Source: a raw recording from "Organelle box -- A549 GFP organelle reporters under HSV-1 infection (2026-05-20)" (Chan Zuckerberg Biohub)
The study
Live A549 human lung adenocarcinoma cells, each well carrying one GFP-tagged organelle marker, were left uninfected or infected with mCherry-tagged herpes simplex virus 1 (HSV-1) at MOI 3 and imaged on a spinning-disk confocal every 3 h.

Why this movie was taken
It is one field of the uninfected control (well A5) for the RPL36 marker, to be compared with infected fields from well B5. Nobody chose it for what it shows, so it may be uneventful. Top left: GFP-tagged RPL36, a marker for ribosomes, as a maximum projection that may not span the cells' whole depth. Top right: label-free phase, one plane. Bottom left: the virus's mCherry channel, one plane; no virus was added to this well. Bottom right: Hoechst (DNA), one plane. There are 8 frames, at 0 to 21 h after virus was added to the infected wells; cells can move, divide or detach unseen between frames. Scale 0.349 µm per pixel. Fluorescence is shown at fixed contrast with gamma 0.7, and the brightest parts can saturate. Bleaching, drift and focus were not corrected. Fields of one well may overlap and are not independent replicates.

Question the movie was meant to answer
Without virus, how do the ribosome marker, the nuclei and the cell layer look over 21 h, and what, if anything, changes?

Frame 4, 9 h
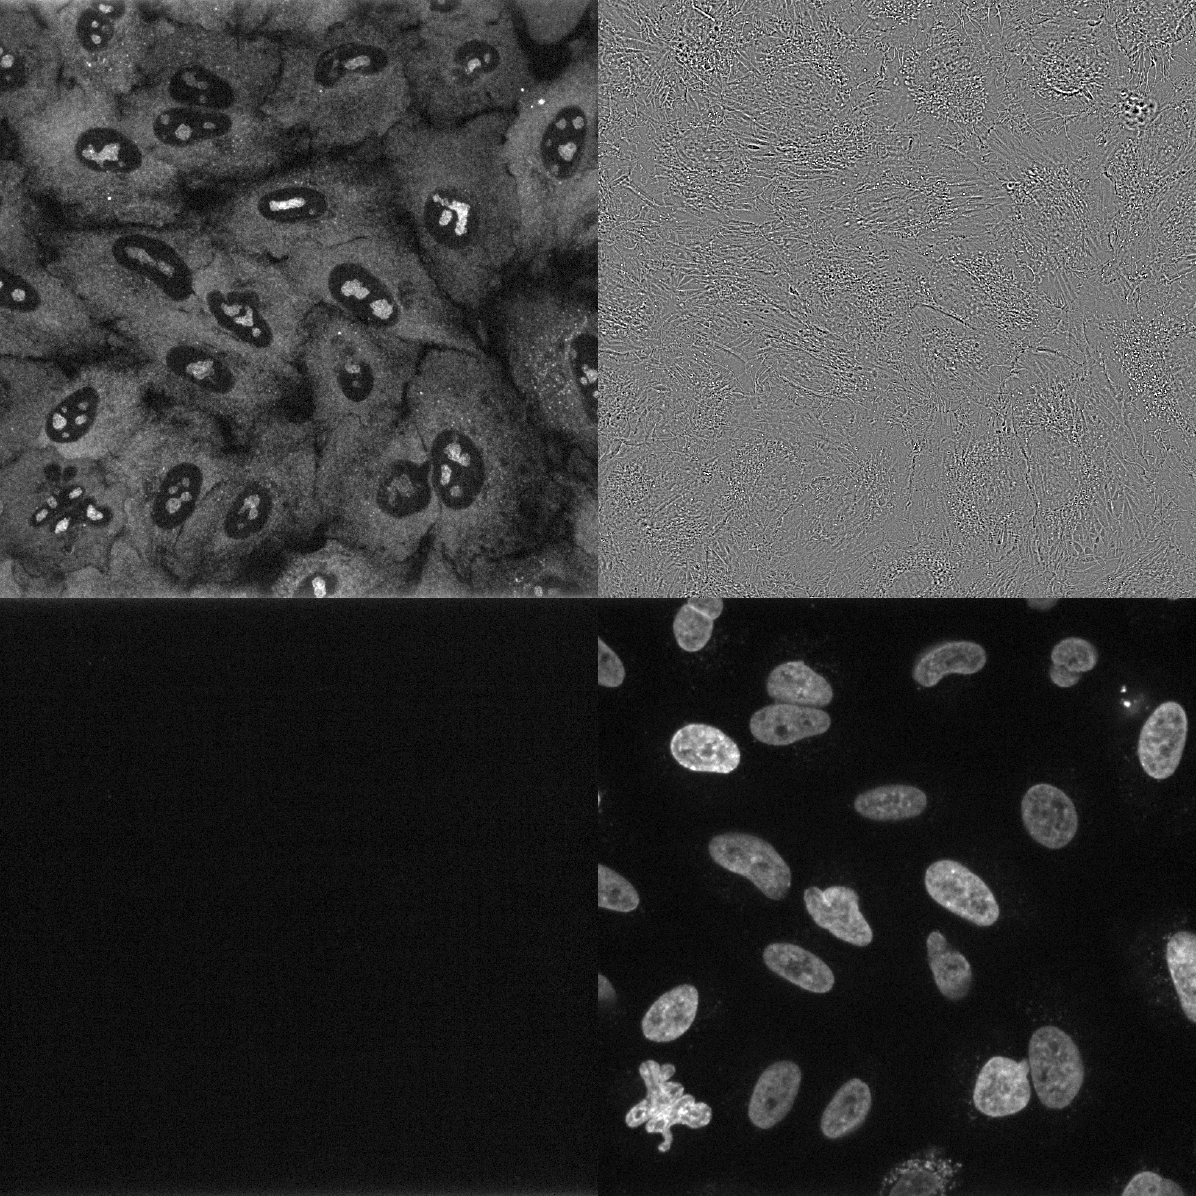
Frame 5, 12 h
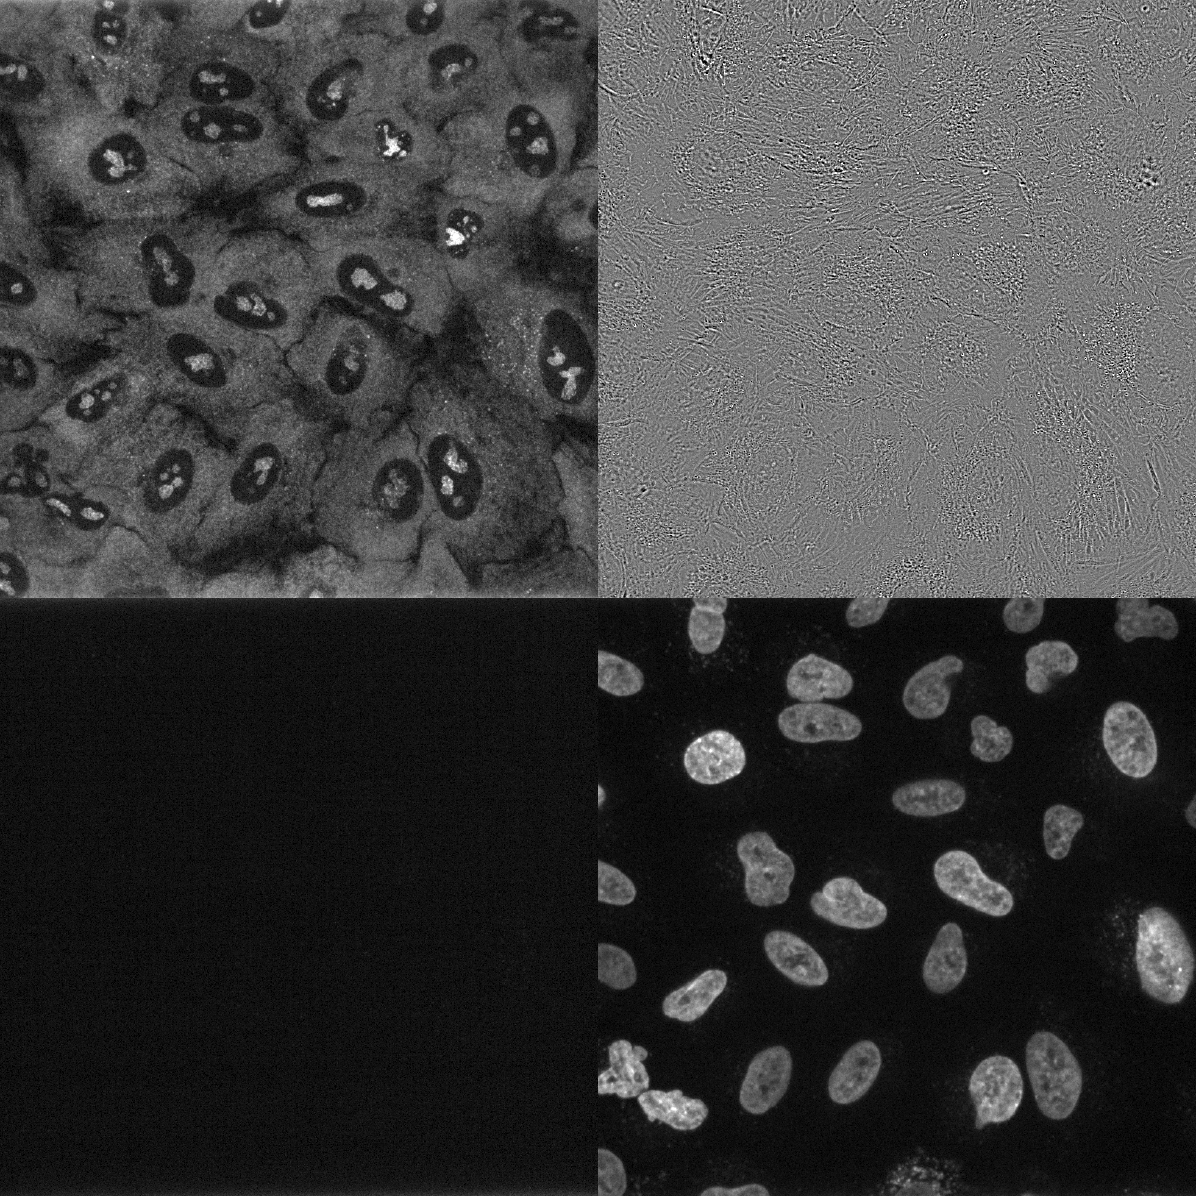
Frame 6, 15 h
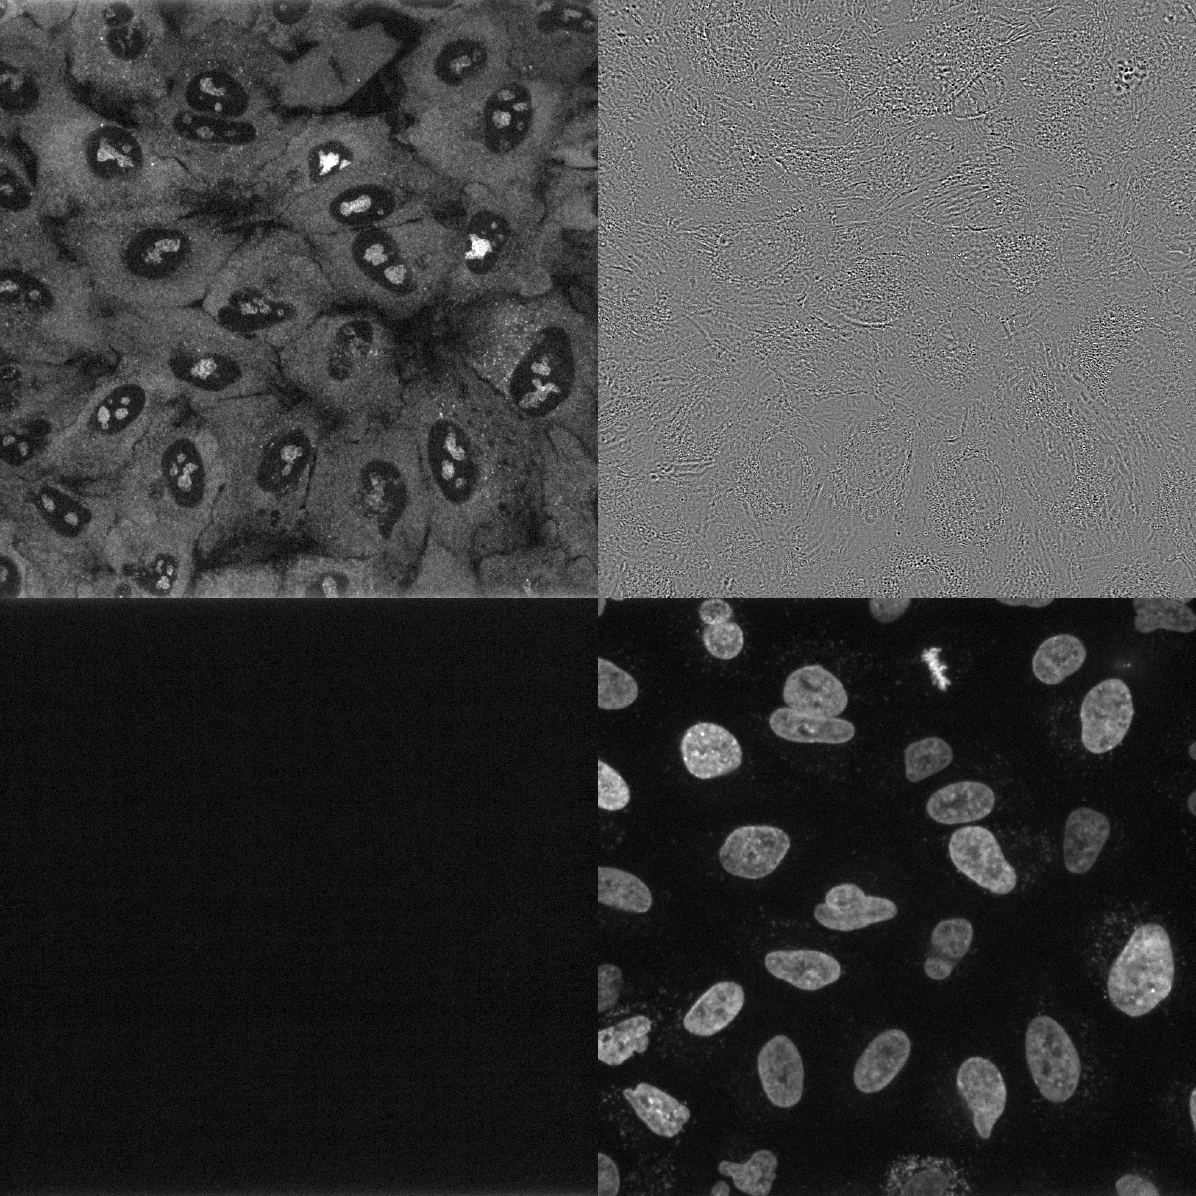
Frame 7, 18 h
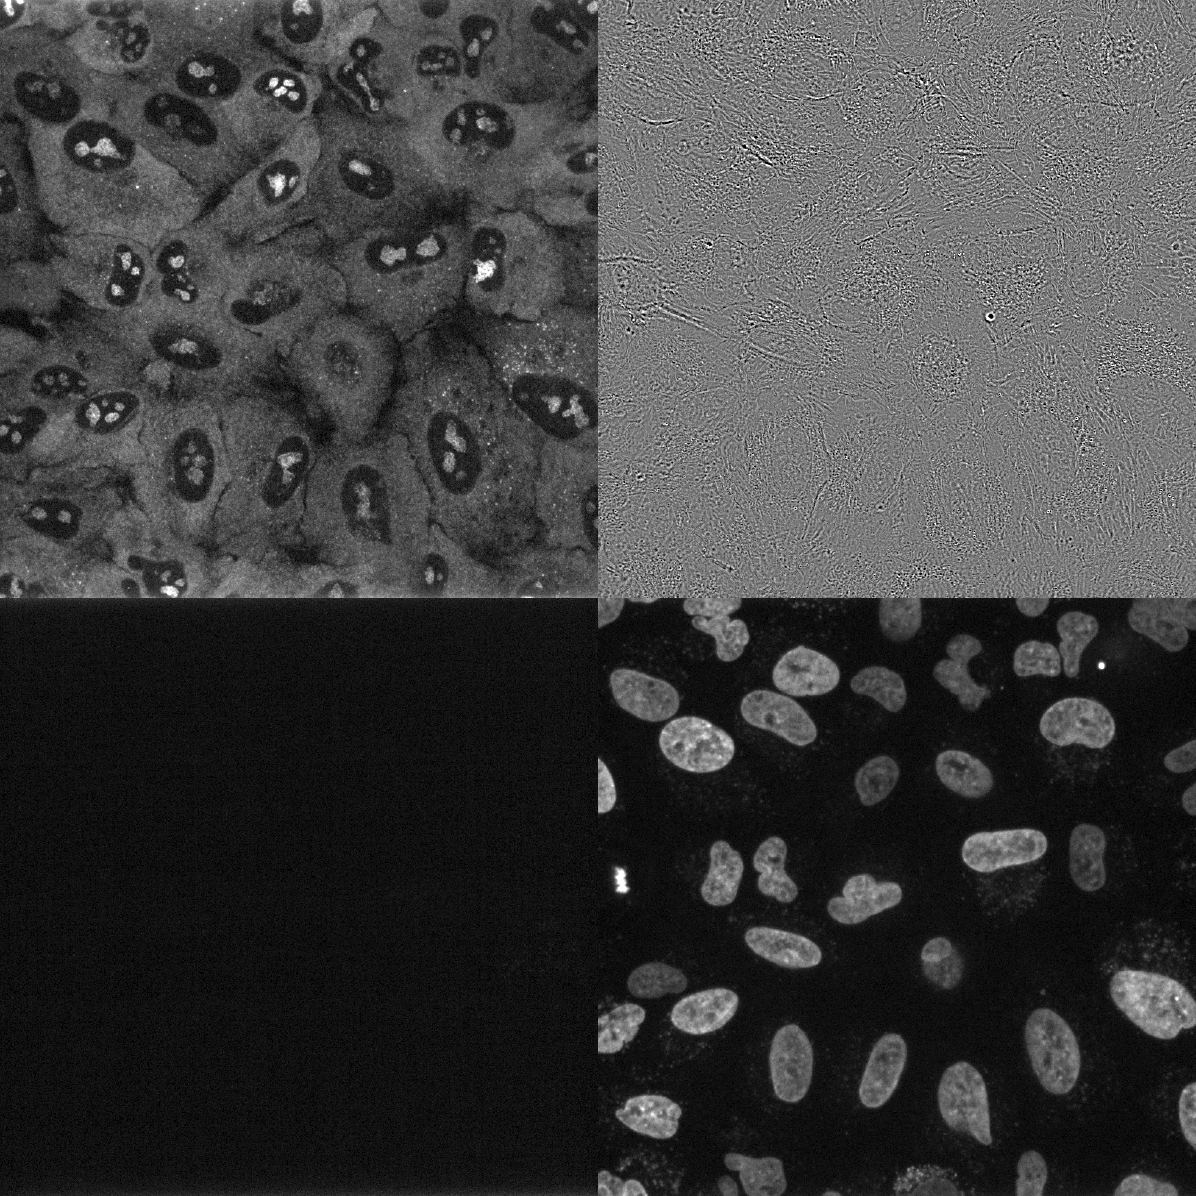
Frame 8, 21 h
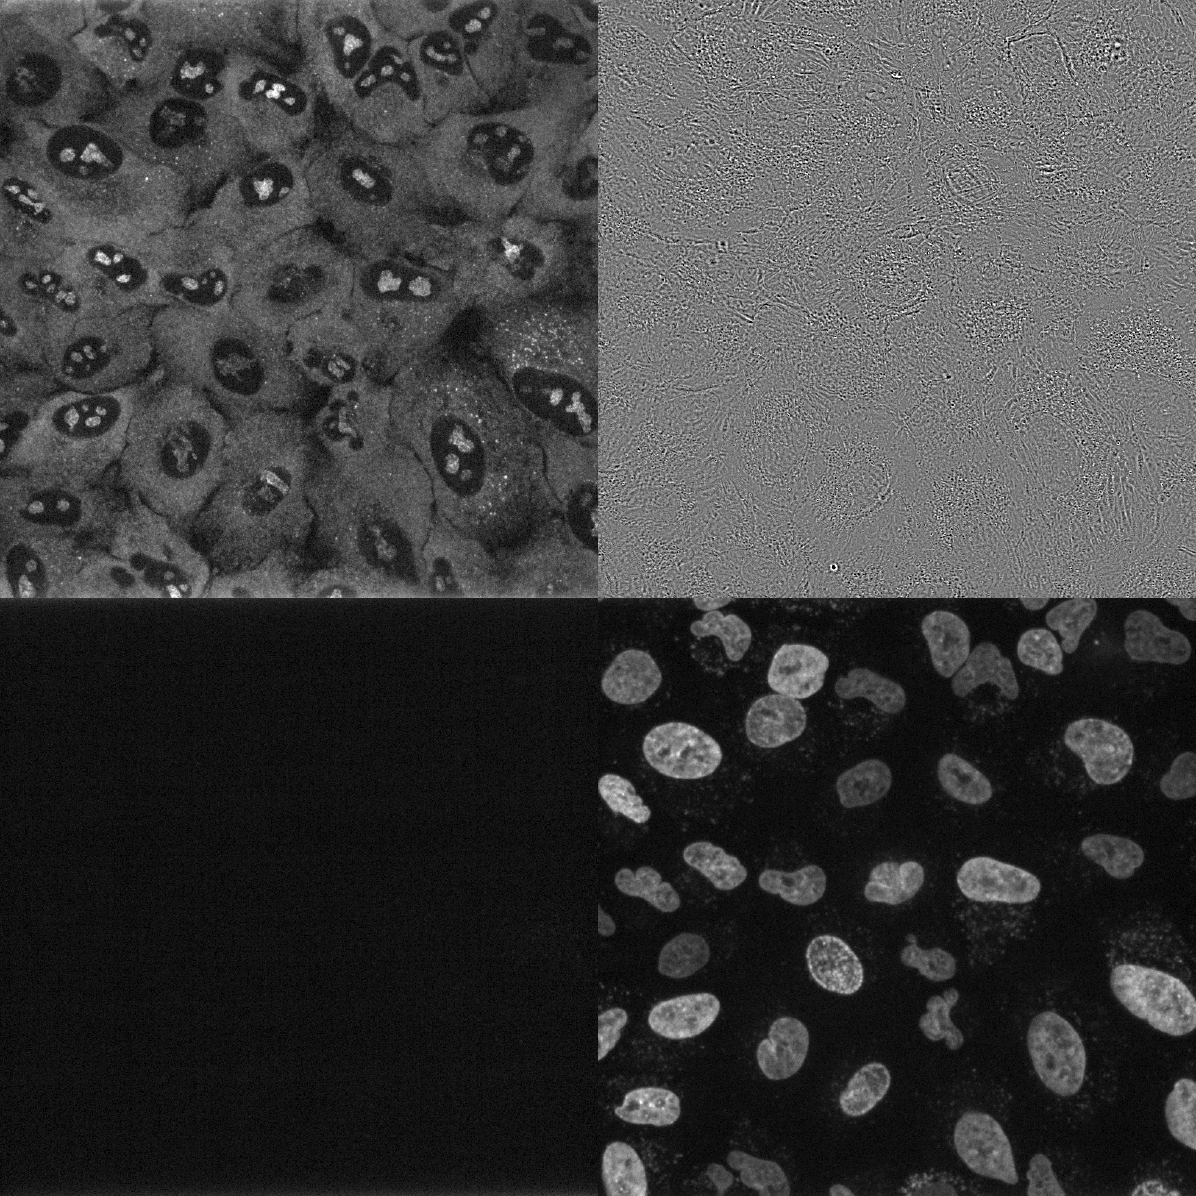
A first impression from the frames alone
Strongly lobed nuclei recur in the probable products of division and become commoner with imaging time, without virus. Seen: most nuclei at 0 h are smooth ovals, while many nuclei that newly appear as probable sister pairs from 12 h are small and multi-lobed. Several lie beside non-dividing cells whose nuclei stay oval, so crowding alone is a weak explanation. Established: lobed nuclei can follow segregation errors, uneven envelope reassembly, or stress during mitosis. Inference: late divisions may be compromised by Hoechst plus repeated illumination, or this clone may often exit mitosis with lobed nuclei. The increase was clear in one of two other uninfected fields but not the other. It matters because lobing could be misread as a viral effect.

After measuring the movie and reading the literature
Freshly divided A549 nuclei are often lobed
In four uninfected fields from one well, 33 of 56 nuclei first seen after a division were lobed, against 96 of 458 counts of other nuclei, but late in two of the fields new daughters were no more lobed than their neighbours, and the cause, including any harm from dye or light, was not tested.

What cannot be shown comes first. The proposed cause, divisions compromised by Hoechst and light, needs dye-free and unimaged wells and resolved anaphase; none exists here. One of the reader's refuting results also appears in part: at 15-21 h new daughters were no more lobed than other nuclei in other3 (5/10 against 19/38) or other4 (1/4 against 9/39).

The observation itself stands. The named lobed nuclei are visible and traceable to a mother or metaphase figure. When a cell divides, the nuclear envelope is dismantled and rebuilt (established). I traced divisions by eye, not blind, in four uninfected fields of one well. Daughters in their first interphase frame were lobed in 33 of 56 cases, other nuclei in 96 of 458 repeated observations. In 27 traced divisions, 19 gave daughters more indented than the mother (p=0.003), 8 did not, and 8 mothers were already lobed; the six earliest divisions barely changed. Counting only daughters that followed a visible mitotic or telophase figure gives 11 of 18, but 3 of 9 up to 15 h. The excess is large in main and other2 and weak in other4.

Could the data's form produce it? Hoechst is one unprojected, resized plane, so lobes could be missed or exaggerated by section height. Against an artefact, the GFP maximum projection shows the same outlines in the divisions displayed, sharpness is steady, and three cut-offs agree. Three-hour sampling hides some divisions, leaving untracked daughters among 'others'.

Lobed nuclei rose from 49/262 observations at 0-9 h to 75/193 at 18-21 h. More daughters in the mixture accounts for roughly 8 of those 20 percentage points (arithmetic on). The rest is a rise within daughters and within others (39/238 to 34/111), for which crowding, unseen daughters or imaging stress are all possible and untested.

New daughters were lobed in 16/35 up to 15 h and 17/21 later, but the trend is not significant without main, other2 or other4, and reverses in other3. Lobed nuclei were present at 0 h, including 6/24 in one infected-well field, so a baseline tendency is at least as likely. Smoothing after division is suggested (main: 8 of 9 daughters gain solidity in the next frame) but the +12 h count, 4/9, goes against it.

The record has no paper and says nothing of nuclear shape. The nearest work opened reports post-mitotic blebs in mouse fibroblasts; only the A549 counts are new. The value is a caution: in these wells, lobing alone should not be read as a viral effect.

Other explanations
1. Cumulative Hoechst plus light worsens late divisions. For: new daughters 16/35 up to 15 h, 17/21 at 18-21 h; anchored on mitotic figures 3/9 then 8/9; a Hoechst derivative plus light impairs anaphase in other lines. Against: not significant without main, other2 or other4; reversed in other3; one well. The needed test, dye-free and unimaged wells, is not available. About 0.25 as a contributor.
2. The line has irregular nuclei anyway. For: lobed and star-shaped nuclei at 0 h in other2 and other3, 6/24 in B5_12 at 0 h, 8/27 mothers lobed. Segregation errors as the reason are untested, since anaphase is not resolved at 3 h spacing. About 0.5 as a contributor.
3. Crowding or squeezing in the closing layer. For: others rise from 39/238 to 34/111, and late in other3 and other4 daughters do not exceed others. Against: main and other2 daughters exceed neighbours in the same frames. Local density was not measured. About 0.35 as a contributor.
4. Focal plane, merged nuclei or threshold. Against: the GFP projection's nuclear shadow shows the same outlines in the seven divisions displayed, sharpness is steady, three cut-offs agree; touching nuclei left in 'others' make that rate too high rather than too low. About 0.05.
5. Observer bias in calling daughters. Against: 11/18 when anchored on mitotic figures. But the tracing was not blind, and the anchored early cases are only 3/9. About 0.15 that it explains much of the excess.

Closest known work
Nearest, PMC13761373 (passages opened): nuclear blebs typically form within 12 h after mitosis in NLS-GFP mouse embryonic fibroblasts. Same: deformity concentrated after division. Differs: blebs rather than whole-nucleus lobes, mouse cells, no Hoechst. Left as new: counts of lobed daughters in Hoechst-stained, uninfected A549 cells from one well.
PMC10509460 (passages opened): SiR-DNA (a Hoechst derivative) gives dose-, time- and light-dependent severe anaphase bridges in RPE-1, DLD-1, HeLa and U2OS. Bears on rival 1; differs in dye, wavelength, line and readout.
PMC10620154 (passages opened): strong 488 nm light prolongs mitosis. Not lobing.
PMC5870926 (passages opened): KPNA7 loss gives mitotic defects and lobulated nuclei in cancer cells; controls show 16-17% aberrant nuclei. Fixed cells, no lineage.
PMC11468280 (passages opened): Hoechst effects on proliferation depend on dose. PMC7289584 (abstract only): faulty coordination of envelope reassembly and segregation gives aberrant nuclei.

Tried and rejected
Solidity without lineage gave a weak, noisy trend because touching oval nuclei merge; replaced by splitting, hand exclusion of merged, mitotic and edge nuclei, and a concavity-depth score. Summed Hoechst of daughters over mother (median 1.25, range 0.79-1.88) is too affected by the single plane to test unequal segregation. The star-shaped nucleus at 9 h in the main movie was considered as one failed division; two crumpled nuclei lie there at 12 h, so it is more likely overlapping or not yet separated daughters; it was counted among 'others', which works against the claim. An uncertain edge pair in other3 at 18 h was not traced as a division. Not run: a paired smoothing test over all tracks, a local-density test, blind tracing, a formal check of field overlap, and the five unopened control fields. Not possible here: dye-free or unimaged wells, resolved anaphase, lamin imaging.

